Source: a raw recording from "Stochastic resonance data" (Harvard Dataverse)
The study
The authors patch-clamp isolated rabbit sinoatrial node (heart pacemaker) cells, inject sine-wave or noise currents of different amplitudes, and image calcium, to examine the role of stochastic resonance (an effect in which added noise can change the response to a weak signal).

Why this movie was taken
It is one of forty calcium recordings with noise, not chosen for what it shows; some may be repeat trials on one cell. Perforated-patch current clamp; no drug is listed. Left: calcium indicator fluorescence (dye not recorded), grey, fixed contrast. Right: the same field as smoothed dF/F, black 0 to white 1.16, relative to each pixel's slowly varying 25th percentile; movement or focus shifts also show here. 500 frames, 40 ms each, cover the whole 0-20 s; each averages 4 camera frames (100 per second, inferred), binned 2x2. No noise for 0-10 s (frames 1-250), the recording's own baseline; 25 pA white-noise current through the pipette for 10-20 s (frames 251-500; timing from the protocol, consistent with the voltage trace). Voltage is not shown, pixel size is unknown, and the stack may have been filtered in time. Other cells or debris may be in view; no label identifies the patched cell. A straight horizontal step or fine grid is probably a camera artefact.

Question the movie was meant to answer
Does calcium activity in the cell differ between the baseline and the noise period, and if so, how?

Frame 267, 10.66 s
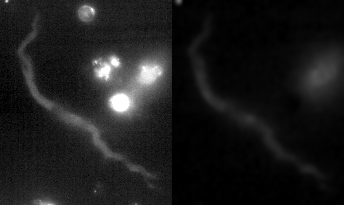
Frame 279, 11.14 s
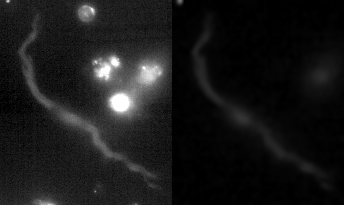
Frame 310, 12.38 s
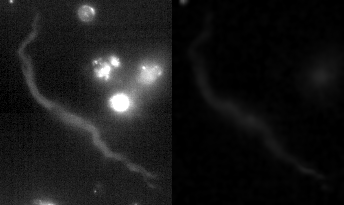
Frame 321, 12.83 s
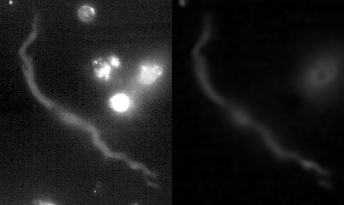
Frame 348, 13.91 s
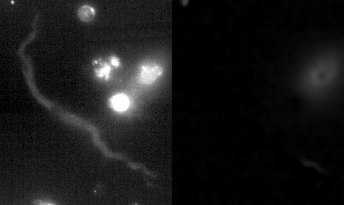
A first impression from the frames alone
Response times may follow a replayed noise waveform. Seen in this movie: calcium rises begin near 10.6, 12.3, 14.0, 14.7 and 15.55 s. The summary reports similar times in recordings 588, 592, 611 and 617 but not in fast-beating 618; that comparison is not visible in these frames. Inference: if the injected waveform was identical, particular depolarising swings set the firing time of quiet cells, while a strong intrinsic clock resists them. This is stronger evidence of drive than the beat count, although some recordings may be repeats of one cell.

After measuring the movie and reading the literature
Different heart pacemaker cells answer noise at same moments
In five separately recorded slow or silent heart pacemaker cells, 14 of 16 beats during injected noise fell within a seventh of a second of a beat in another of the cells, as if each had received the same recorded noise current.

The decisive test, comparing the injected current between files, could not be run: no current or voltage trace was available. What follows shows shared timing; the shared cause is inferred.

Dormant and slow sinoatrial cells sit near threshold. Given a fluctuating current, do they fire at times of their own or at times set by the current? The first reader proposed that the same noise was replayed and set the times.

The timing is shared. In 590 beats begin at 10.70, 12.42, 15.59 and 18.36 s, with weak rises peaking at 14.07 and 14.83 s. Four other cells, clearly different in shape, respond at matching moments. Of 16 beats in noise, 14 have a partner within 0.15 s in another cell, against 5.0 expected (p=0.0003); 0 of 7 baseline beats do. The result survives other windows and removal of the first response (11 of 13). It leans on the most active cell: without 592 it is 6 of 10, p=0.039. Small rises agree independently: with beats masked, mean pair r is 0.277 against a null of 0.095 +/- 0.029, and 0.082 at baseline.

Some measurements go against a simple reading. 617's small rises match only with a 40-80 ms lead, unexplained. Two beats have no partner. 590's weak rises alone lie within its baseline range. Some pairs are not significant alone.

The pattern resembles a graded vote: near 10.6, 14.05 and 15.6 s some cells beat and the rest show weak rises. Voltage-driven calcium entry would explain this but is untested.

Neither display processing nor averaging explains it, since raw fluorescence agrees and baseline does not. Neighbouring objects do not follow. Empty boxes in 592 and 611 did at first; masking the cell's beats, or removing its trace, largely abolishes this, so it was probably glow. I commit to one replayed waveform in these five recordings (about 92 %).

That a strong clock resists rests on one fast cell, 618, from a joined file. Noise slowed it (0.355 to 0.377 s) and raised cycle SD from 9 to 26 ms. Its cycles did not clearly follow the shared drive, yet its phase velocity hinted that they might. Not established.

The paper (PMC13174630) reports awakening, rate, rhythm and Vm-Ca coupling; I found no cross-cell timing or statement of a repeated waveform, but the supplement was unavailable. The nearest known result is reliable spiking of cortical neurons to repeated current (PMC3475656). What is left as new is a cardiac, calcium-level case in five cells, and a caution: counts from these cells may sample a single noise realisation.

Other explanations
1. Chance alignment of sparse beats: about 1 %. Against: p=0.0003 for beats, p=0.001 for small rises, null at baseline. For: only 16 beats, and p=0.039 without 592.
2. Repeat trials of one cell: about 2 %. Against: five clearly different shapes and surroundings. A repeated cell would still need a repeated stimulus to match over 10 aperiodic seconds.
3. Shared light, camera or electrical pickup: about 2 %. Neighbouring objects in 590, 592 and 588 do not follow (r 0.04-0.09). Empty boxes in 592 (0.36) and 611 (0.28 with offset) did correlate at first. With own beats masked, 592's box falls to -0.03; 611's stays at 0.25 (null SD 0.11) but falls to 0.10 once its own cell's trace is removed, so glow is the likely source. Removing the box trace from the cell leaves r 0.28-0.59 in four cells, 0.16 in 617 (zero lag).
4. Reset at noise onset, then each cell's own rhythm: about 2 %. Against: still 11 of 13 beats paired after the first response is excluded.
5. Display processing: about 1 %. The dF/F normalisation cannot align separate recordings, and raw fluorescence gives the same result (0.308 in noise, 0.007 baseline). Averaging to 40 ms, or any depositor time filter, blurs onsets by frames but would not create agreement only during noise. The whole 20 s was used, not an excerpt.

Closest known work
Nearest: PMC3475656 (opened): cortical neurons given repeated fluctuating current fire reliable, precisely timed spikes; it says trials can be read as an ensemble of similar neurons and cites Mainen and Sejnowski 1995. Same principle; differs in cell type, time scale and in voltage spikes rather than Ca. Left as new: the shared timing in five sinoatrial cells, including small calcium rises in cells that did not beat.
PMC13174630 (opened): same data; noise wakes cells and boosts subthreshold Ca; no cross-cell timing found.
PMC4014400 (opened): rhythmic subthalamic neurons under current noise; a phase model explains over 80 % of spike-time variance. Suggests a fast clock such as 618 would be perturbed predictably rather than immune.
PMC9059386 (opened): review of biological noise in pacemaking; no shared-waveform test in the passages read.
PMC9832296, PMC3605500 (abstracts only): uncoupled oscillators or neurons with common input or noise.
Searches for sinoatrial or cardiac frozen-noise timing found no direct match.

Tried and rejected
- Noise-triggered average and current-trace comparison: could not be run, no current or voltage in the files given.
- Zero-lag beat-masked correlation for every pair: fails for 617; works with +/-2 frames. 590-592 is marginal (p=0.057).
- Leave-one-out on beats: without 592, p=0.039.
- All-rise rank tests: 590-611 (p=0.11) and 617-611 (p=0.17) are not significant alone.
- 618 locking to the shared drive: not clear, weak hint in phase velocity.
- Background trace for 588 was constant, so its background correlation, and the p printed with it, in a check are meaningless; replaced by boxes.
- 'Empty field is silent' as a clean control: failed in 592 and 611 at first; explained largely by glow.
- 590's weak rises taken alone: within its baseline range. In 590 the 14.05 s map is patchy and a nearby object also brightens.

